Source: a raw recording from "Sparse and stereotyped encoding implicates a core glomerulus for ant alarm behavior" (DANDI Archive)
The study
The authors image odour-evoked calcium responses in the antennal lobe, the brain's first smell centre, of living clonal raider ants (Ooceraea biroi). The collection covers alarm pheromones, general odorants and a paraffin oil control in several ants, to ask how alarm pheromones are represented across glomeruli and how alike this is between individuals.

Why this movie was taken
It is one trial of many, not chosen for what it shows, and may be uneventful. A worker 97-104 days into adulthood (ObirOrco-QF2, 15xQUAS-GCaMP6s, ie1-DsRed) got the alarm pheromone 4-methyl-3-hexanol (48%) from 2.3 to 7.3 s. GCaMP6s in olfactory sensory neuron axons brightens as calcium rises. Right antennal lobe; up lateral, right anterior, though the picture may be rotated or mirrored. Two-photon, 40 volumes at 0.83 per second (about 1.2 s per frame), 0 to 47.18 s; 0.385 µm pixels. Left: fluorescence, maximum projection of 8 of 33 planes (35-140 µm deep), dim planes brightened. Right: largest dF/F among those planes against the first two volumes, black 0% or less, white +179%; falls are hidden. Sideways movement was corrected per plane; movement or depth drift can still cause speckle, patches or bright edges. Bleaching was not corrected. Depths are merged.

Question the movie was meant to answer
Does fluorescence in the antennal lobe change around the odour pulse, and if so where, when and for how long?

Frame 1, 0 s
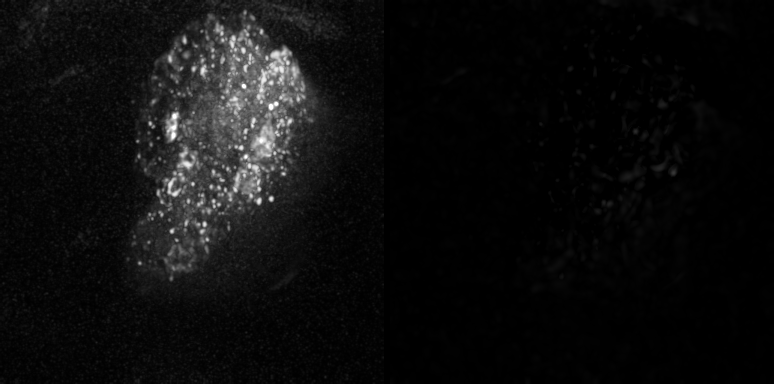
The antennal lobe is at rest here, before any odour arrives, and its olfactory sensory neurons set only a baseline level of GCaMP6s fluorescence. These neurons sit in the antenna, and those expressing the co-receptor Orco carry the indicator into the lobe along their axons. In insects generally, axons of neurons with the same odorant receptor converge on one glomerulus, where they synapse onto projection neurons and local interneurons. Clonal raider ants have roughly 500 glomeruli, reflecting a greatly expanded receptor family. When an odorant opens receptor–Orco channels, spikes reach the terminals and calcium enters, so brightening reports sensory input rather than the lobe's output.

The labelled axons fill an elongated neuropil that ends sharply at the lobe's edge, with diffuse glomerular patches and many bright puncta. The puncta could be axonal varicosities or indicator aggregates, so their brightness need not mean activity. The dF/F map is nearly black, as expected because this volume is part of its own baseline; the faint flecks and crescents probably reflect small movements or noise.

The coming 4-methyl-3-hexanol pulse tests whether this alarm pheromone recruits a few glomeruli or many, and how long their terminals stay active.

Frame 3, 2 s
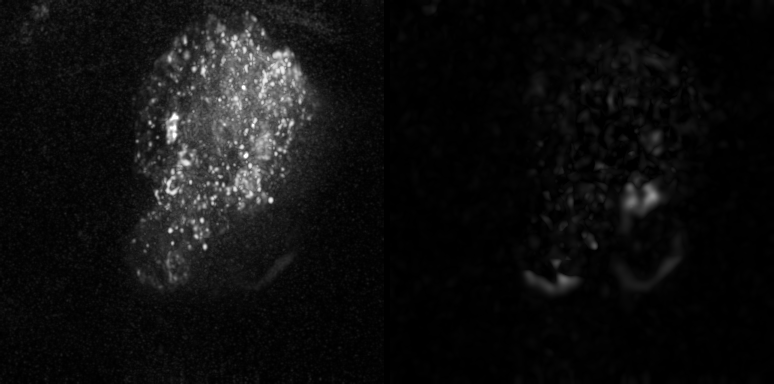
The lobe shifts just as the odour pulse begins, and nothing here yet needs to be a sensory response. This volume starts about 0.1 s after the valve opens, before much odour can have reached the antenna, opened receptor–Orco channels and let calcium build in the axon terminals. In a comparable set-up for this ant, the first five volumes are used as baseline because responses are typically not yet detected (PMC11265976).

A smooth, two-part patch of raised dF/F does appear at the lobe margin, by a diffuse glomerular region, with a fainter spot further inside. It arrives in the same volume as a thin bright crescent along the rim of the narrow end, which extends further outward while its puncta rearrange. Labelled terminals carried into the sampled depths would look like this. The planes lie 15 µm apart, about the size of a glomerulus, so a small shift can swap one glomerulus for another.

The arc beyond the labelled axons, already faint at 1 s, is probably displaced tissue or a sheath. Calcium in one receptor's terminals should instead fill a glomerulus and persist without the crescents, so the next volumes are the test.

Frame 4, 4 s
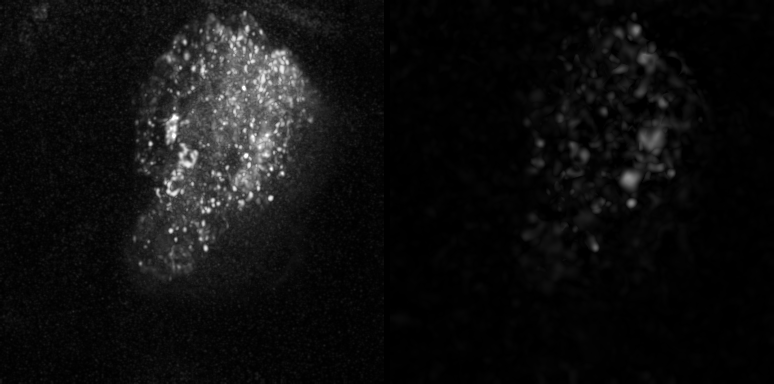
The antennal lobe is now about 1.3 s into the odour pulse, but its Orco-expressing axons show no convincing response yet. The faint inner spot has broadened into a V-shaped patch, and a second, rounder patch has appeared between it and the lobe margin. Calcium building in the terminals of one or two glomeruli could produce such patches. However, they arrive together with compact flecks across the whole broad end as its puncta rearrange, so a depth shift that swaps one set of labelled terminals for another is at least as likely. Only patches that keep rising in place while the lobe moves back would count as sensory input.

The two-part marginal patch has gone while odour is still on, together with both rim crescents, as the lobe's narrow end drew back. That joint loss fits brief displacement rather than calcium, which slow GCaMP6s would not shed within one volume. There is no widespread recruitment.

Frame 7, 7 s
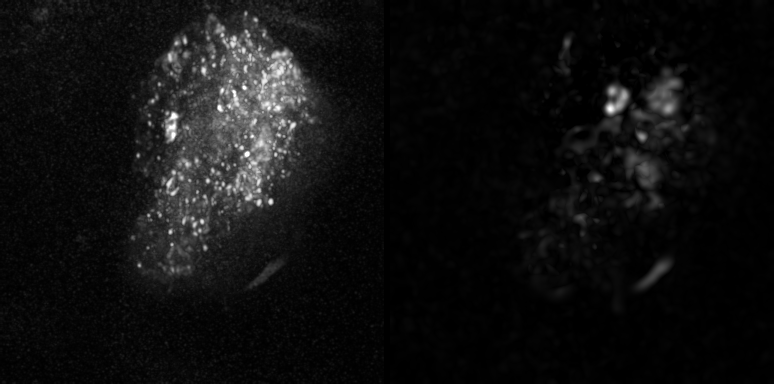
The antennal lobe now shows its first candidate response: one compact territory about 10 µm across, near the middle of the broad end. It appeared faintly at 5 s, doubled in brightness at 6 s and stays bright at 7 s, as the pulse is ending. That build-up fits firing of Orco-expressing axons tuned to 4-methyl-3-hexanol, with calcium and slow GCaMP6s summing in their terminals. Its break-up into bright points around a dimmer centre could instead be puncta shifting into view.

The V-shaped patch kept its shape through 6 s but is lost at 7 s, and the rounder patch had already gone by 6 s with odour still on. Calcium should not leave terminals this fast during stimulation, so both probably marked a brief lobe position.

The lobe is still moving: a bright streak came in outside the labelled axons at 6 s, and puncta rearranged by 7 s. The two broad patches new at 7 s, one beside the compact territory, therefore could be activity or depth shift. Any recruitment still looks local.

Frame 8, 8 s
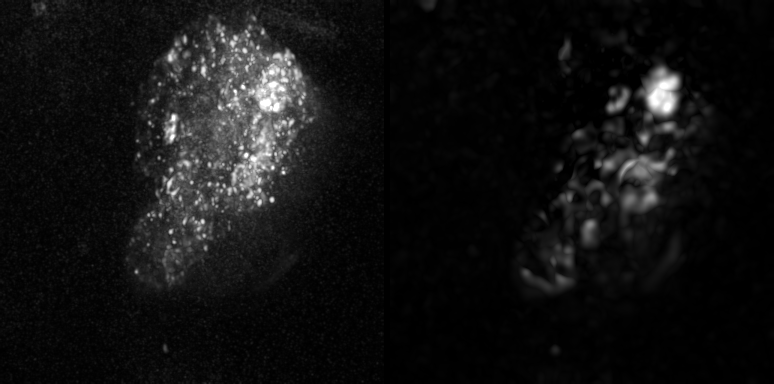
The antennal lobe now shows its clearest response: Orco-expressing axons strongly brighten one large territory, about 18 µm across, in the broad end near the lobe margin. This is the broad patch that appeared beside the compact territory at 7 s. It has intensified in place with much the same lobed outline, and its raw fluorescence has jumped about 40% above its starting level, so calcium entry is more likely than the depth shift I left open. It grew mostly after the valve closed, about 1.2 s ago. Part of that lag is probably odour travelling to the antenna: in a comparable set-up responses typically start after the fifth volume and are measured as peaking at volumes 9 to 14 (PMC11265976). Lingering odour, slow GCaMP6s or late-firing neurons may add to it.

The compact territory has dimmed but kept its curved, beaded shape, which fits falling calcium in the same terminals, though a depth change could also dim it.

Elsewhere, the lobe's narrow end extends outward again, with crescents at its rim. The second broad patch has become arcs and blobs, so displacement probably contributes there. The convincing activity remains local.

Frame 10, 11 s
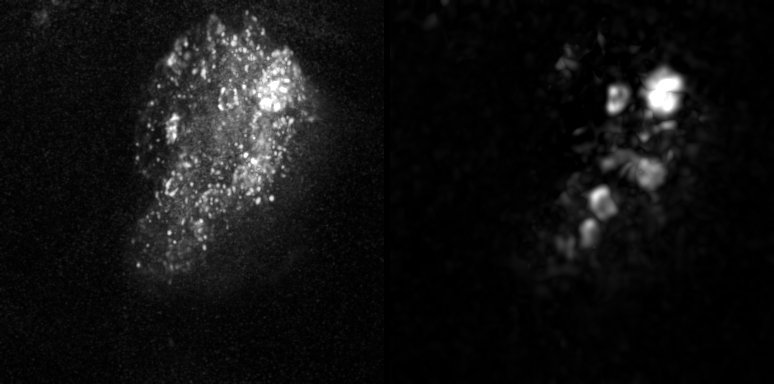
The antennal lobe is still active about 3.5 s after the pulse, and Orco-expressing axons now appear to drive several discrete glomeruli. The largest territory is at its brightest, with the same lobed outline. The compact one has brightened again as a beaded ring, also visible in the raw fluorescence, so its dimming at 8 s was probably a depth change rather than falling calcium.

Toward the narrow end, a ring appears at 10 s and strengthens by 11 s, beside a small oval that has grown since 8 s. The second broad patch has resolved into a rounded territory, so calcium there is now likelier than I judged. Rim crescents vanished as the narrow end drew back while these patches persisted, which favours activity, although streaks beside the rounded patch suggest residual movement.

In honeybees, sensory axons end mainly in a glomerulus's outer rind, which could explain the rings. Slow indicator decay alone would not make signals rise after the pulse; odour reaching the antenna late or lingering there, or continued firing, could, but depth drift may contribute.

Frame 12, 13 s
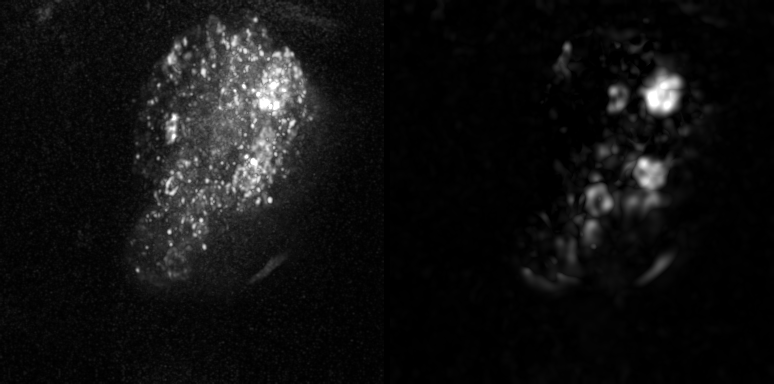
The antennal lobe appears to be starting to recover, unevenly, about 6 s after the pulse. Orco-expressing terminals still hold raised calcium in the same discrete territories, so these are probably real glomerular responses. The compact territory and the ring toward the narrow end hold through 12 s, then dim by 13 s with their outlines kept; the neighbouring oval fades too, and the largest territory dims slightly but remains strongest. Calcium clearance as firing wanes would explain this, although one volume of decline could also be a depth shift.

The rounded territory does the opposite, brightening at 13 s into a sharply bounded patch with small dark gaps. Its sensory neurons may fire longer, or the glomerulus may have moved into better focus. Movement is a serious alternative: a streak outside the labelled axons returns at 12 s, and a rim crescent joins it at the narrow end at 13 s. The diffuse patch beside the rounded territory strengthens again at 13 s, in the same place where it accompanied the rim crescents at 2 s and 8 s, so displaced terminals explain it better than new calcium.

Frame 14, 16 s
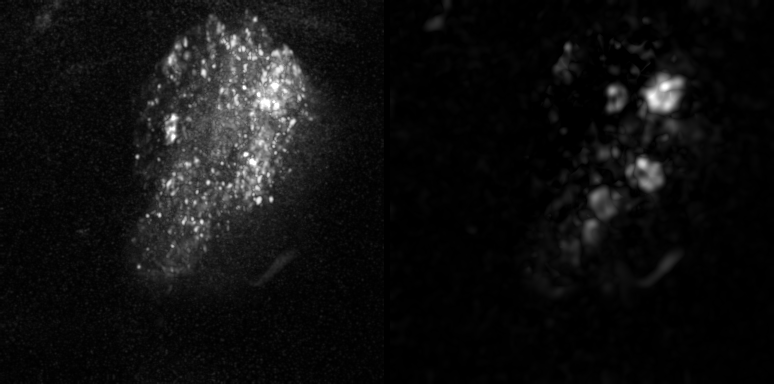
The antennal lobe is recovering slowly, and about 8 s after the pulse Orco-expressing terminals still hold raised calcium in the same few glomeruli. The largest territory keeps its lobed outline but has already lost about a third of its raw-fluorescence rise by 15 s compared with 11 s, and is little changed at 16 s. The rounded territory now fades modestly too, so its rise at 13 s did not begin a separate, growing response. The compact territory remains weak but recognisable. This gradual, in-place decline fits waning input and calcium clearance, probably prolonged by lingering odour or continued firing, though bleaching may add a little.

Movement still distorts single volumes. The ring toward the narrow end dims at 15 s, then looks more filled at 16 s, while the neighbouring oval partly recovers; a different depth through the same glomeruli is likelier than renewed input. The diffuse patch beside the rounded territory disappears at 16 s together with the narrow-end rim crescents, which favours displacement over calcium there.

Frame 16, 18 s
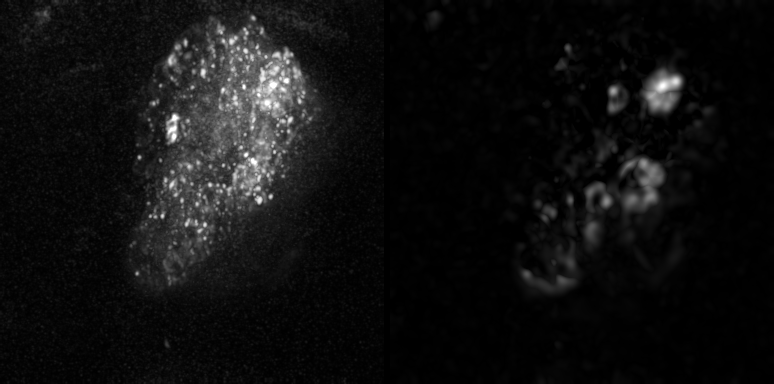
The antennal lobe is still recovering nearly 11 s after the pulse, with Orco-expressing terminals holding raised calcium in the same few glomeruli. The largest territory remains strongest, but by 18 s its inner part has lost about a third of its signal while the band toward the lobe margin brightens. Falling calcium would not raise the band, so a depth change, or a second glomerulus there, is mixed into the decline. The rounded territory holds through 17 s and then weakens, and the oval toward the narrow end stays at its lowered level. The overall in-place decline fits waning input and calcium clearance. GCaMP6s decay alone normally takes only a few seconds, so lingering odour or prolonged firing probably contributes.

The ring beside the oval has regained its dark centre, which supports my reading that its filling at 16 s was a depth change. The compact territory's dip at 17 s and partial return at 18 s are probably the same effect.

The diffuse patch beside the rounded territory returns at 17 s and broadens by 18 s, together with the narrow-end rim crescents. This repeated pairing points to lobe movement rather than new firing.

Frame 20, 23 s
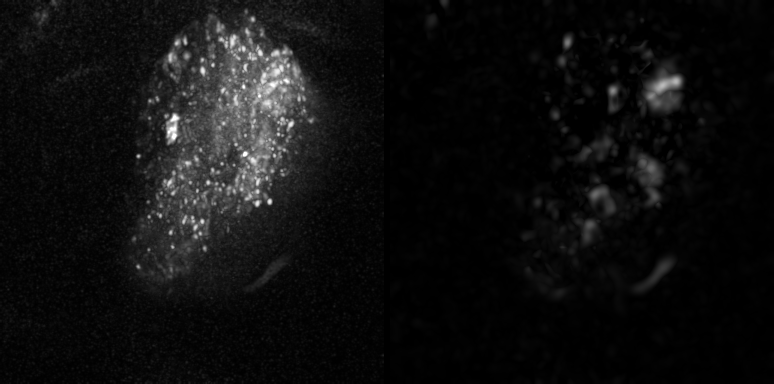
The antennal lobe keeps recovering, but about 16 s after the pulse Orco-expressing terminals still hold raised calcium in the same few glomeruli. The largest territory remains strongest and falls below half of its peak by about 21 s; its inner part fades more than the beaded band toward the lobe margin. Terminals there may clear calcium more slowly or still receive input, or the band may belong to a second, overlapping glomerulus, since depths are merged. The rounded territory has lost much of its signal. The ring holds through 22 s before dimming, while the oval fades after a brief rise at 19 s. Unequal decline suggests that sensory input wanes at different rates, although bleaching and depth shifts add uncertainty.

The diffuse patch beside the rounded territory keeps a core at 19 s, when the narrow-end rim crescents vanish, and brightens at 22 s while they stay faint, so it does not follow the crescents exactly. It still needs no calcium signal: the same patch was at least as bright at 2 s, before any convincing odour response. Displaced, already bright terminals remain the simplest reading. The streak outside the labelled axons, strong at 19 and 23 s, shows that movement continues.

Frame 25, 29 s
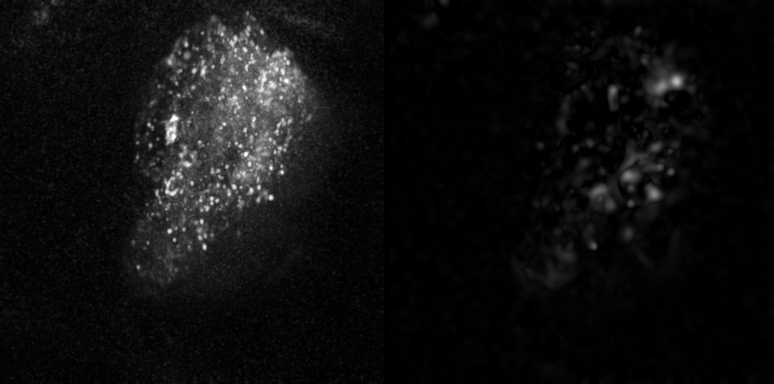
The antennal lobe is still recovering about 21 s after the pulse, and the calcium signal in its Orco-expressing terminals keeps shrinking in some glomeruli. The inner part of the largest territory fades almost completely by 27 s, leaving the band toward the lobe margin, which narrows to two bright spots by 29 s. Its stepwise loss fits terminals that clear calcium or lose input at different rates, but a second glomerulus or a lasting depth change could also explain it. The oval fades, while the compact territory and ring hold through 28 s.

A small spot at the lobe margin beside the rounded territory brightens at 24 s and stays until 28 s. It starts as puncta rearrange and the narrow-end crescent strengthens, and it lies where the two-part patch lay at 2 s, before any convincing response. Displaced bright terminals therefore explain it without late firing, even though it outlasts a weakening of the crescent at 25 s. The rounded territory fades by 25–27 s, then returns broken at 28 s and becomes branching streaks and dark-rimmed spots at 29 s, which points to displaced tissue rather than renewed input.

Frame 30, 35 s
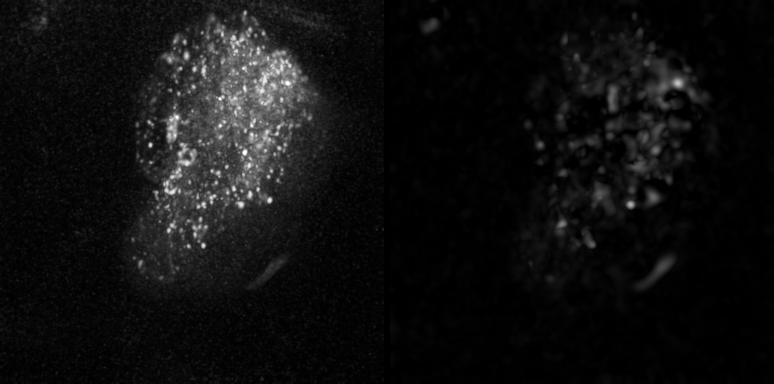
The antennal lobe seems to be near the end of its recovery about 28 s after the pulse, but a progressive tissue shift now obscures what calcium remains. In the largest territory, the two bright spots reduce to one, which keeps both its place and its brightness through 35 s. Residual calcium in Orco-expressing terminals should go on fading, so a displaced, constantly bright varicosity fits this spot somewhat better.

The patches toward the narrow end brighten at 30 s, dim at 31 s, return at 33 s and fade by 35 s. Terminals swinging through the sampled depths explain this better than repeated firing.

From 33 s, a fine mosaic of weak rises and dark gaps spreads through the broad end as its puncta rearrange. Its pattern resembles that of 4–5 s, and the round patch of that time comes back in the same place at 33 s, with a weaker rise where the V-shaped patch lay. The lobe is therefore probably drifting toward a position it briefly held before the response, making delayed widespread recruitment unlikely. The streak outside the labelled axons, formerly intermittent, stays present from 30 s, also in raw fluorescence.

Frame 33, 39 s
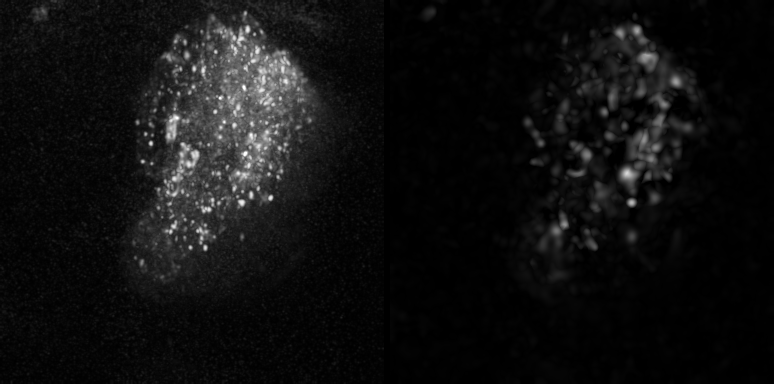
The antennal lobe gives no convincing sign of renewed odour input about 32 s after the pulse, and tissue movement now dominates. The streak outside the labelled axons fades at 36 s and is gone by 39 s, also in raw fluorescence, as the lobe goes on shifting. The mosaic persists across the broad end and sharpens into small spots, short streaks and dark gaps, which fits displaced puncta better than calcium filling whole glomeruli. Its pattern closely resembles that of 4–5 s, before the response, so it probably marks a lobe position rather than late sensory firing.

In the largest territory, the single remaining spot keeps its place through 39 s without growing. One displaced varicosity or stable residual calcium could explain it.

A small patch nearby, toward the broad tip, strengthens from 36 to 38 s and holds, while a compact spot beside the site of the rounded territory appears at 39 s. That spot lies where the round patch stood at 4–5 s, which makes late firing unlikely there; the patch toward the tip arises among rearranging puncta and is probably also a depth shift. The narrow end's faint, diffuse rise from 38 s is ambiguous.

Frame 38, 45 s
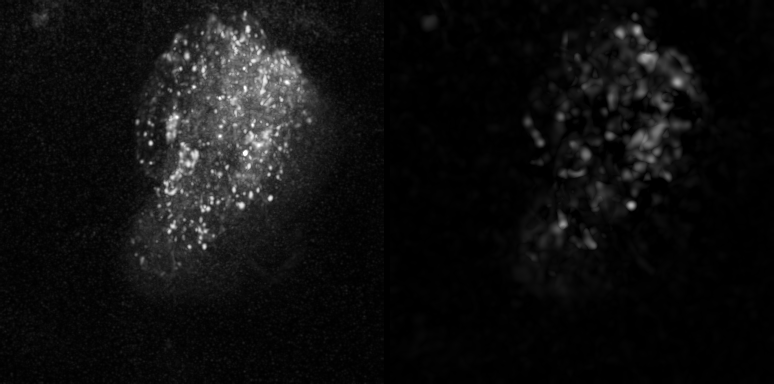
The antennal lobe still shows no convincing new odour input about 38 s after the pulse, and the late candidates from 39 s behave like depth shifts. The compact spot beside the site of the rounded territory vanishes within one volume, returns at 42 s and is gone again by 44 s. Calcium could rise that fast, but slow GCaMP6s would rarely lose a strong signal so abruptly and repeatedly. The small patch toward the broad tip likewise dims sharply at 44 s and returns at 45 s with the same shape, as expected if labelled terminals leave and re-enter the sampled depths.

The lobe is still moving: the streak outside the labelled axons returns from 41 s, peaks at 44 s and almost disappears by 45 s, while a small marginal patch comes and goes with it. The narrow end's diffuse rise also wavers.

In the largest territory, the remaining spot holds without growing. That persistence could be residual calcium, but a displaced varicosity is at least as likely, so the response's exact end stays hidden.

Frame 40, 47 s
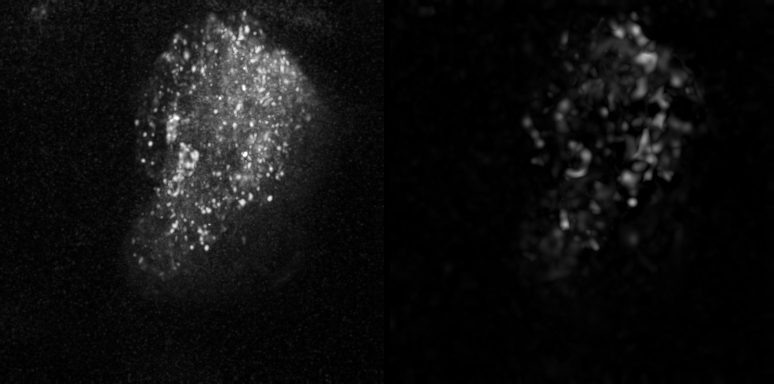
The antennal lobe ends the recording with no convincing new sensory input about 40 s after the pulse. In the largest territory, the lone spot in its Orco-expressing terminals dims through 46 and 47 s. That would fit a last loss of calcium, but the nearby margin arc breaks into fine lines as it dims, so a depth shift is equally possible. The small patch toward the broad tip holds. In the middle of the broad end, streaks narrow and separate as puncta rearrange, while the compact spot beside the site of the rounded territory returns at 46 s and stays; it has come and gone there since 39 s, so displaced terminals are likelier than late firing.

Over the whole trial, the best-supported response is a rise in a few discrete glomeruli, starting late in the pulse, strongest from about 8 to 13 s and waning unevenly to half by about 21 s in the largest. Movement hides its end, and one trial without its paraffin oil control cannot show which part is specific to 4-methyl-3-hexanol.

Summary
Olfactory sensory neurons carry odour information from the antenna into the antennal lobe. In insects generally, axons sharing a receptor converge on one glomerulus, so brightening of GCaMP6s in one territory reports calcium entering those terminals. At 0–1 s the lobe was near baseline. Movement began around 2 s, and the patches at its margin at 2 s and in the broad end at 4–6 s were probably displaced terminals, because the same patches reappeared later with lobe movement. A compact territory rose from 5 to 7 s, late in the pulse. Beside it the largest territory appeared at 7 s and was strong by 8 s, just after odour ended. An oval toward the narrow end, a neighbouring ring and a rounded territory had joined by about 11 s. These few glomeruli peaked at about 11–13 s while much of the lobe remained dark, then waned unevenly; the largest was below half by about 21 s. From 33 s, rearranging puncta covered the broad end with a weak mosaic resembling that of 4–5 s, which hid the end of recovery. No convincing new input followed.

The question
Partly. Fluorescence did change around the pulse: about five discrete territories, roughly 8–18 µm across, rose, two in the broad end and three from its lower part toward the narrow end. The clearest evidence is the largest territory, whose raw fluorescence rose about 40% by 8 s and nearly 50% at 11 s, kept its outline at 16 s and was back near its starting level by about 29 s. Onset was about 5–7 s for the first two and 8–11 s for the others, with strongest signal at roughly 8–13 s. In a second trial of the same odour in this ant, the largest and rounded territories and the oval–ring pair rose again from 7–8 s, so these four are repeatable; the compact one was not clear there at the same time. Exact onsets, end and number of glomeruli remain uncertain because the lobe moved and planes 15 µm apart can miss a small glomerulus. The largest territory did not respond in this ant's trial with 3% 6-methyl-5-hepten-2-one, which argues against a pure airflow effect, but without the paraffin oil control, and at unequal concentrations, specificity for 4-methyl-3-hexanol is not shown.

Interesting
1. The response starts late and outlasts the pulse: the largest territory stays above half its peak until about 12 s after the valve closes. The late start is probably mostly odour delivery, since responses in a comparable set-up typically begin after the fifth volume and are measured at volumes 9–14 (PMC11265976). Lingering odour or prolonged sensory firing could sustain it, since GCaMP6s alone normally decays within seconds. I am confident of the persistence, not its cause. Measuring odour at the antenna with a photoionisation detector while recording antennal spikes would separate the two.

2. Glomeruli seem to rise and fade at different times: the compact territory leads, and the rounded one brightens until 13 s. Receptors may differ in sensitivity, or local inhibition may shape the terminals. Confidence is low, because the territories brighten and dim with lobe movement and the compact one did not lead in the repeat trial. Repeated trials with three-dimensional registration, several concentrations and blocked GABA receptors would test this.

3. The compact territory and the ring toward the narrow end often look like rings with dim centres, as at 11 s. Sensory terminals may occupy a glomerulus's outer rind, as in honeybees. Confidence is low to moderate: another ant given the same odour also showed a clear ring, but here the second ring sometimes fills. High-resolution imaging of labelled axons with a synaptic counterstain would show their distribution.

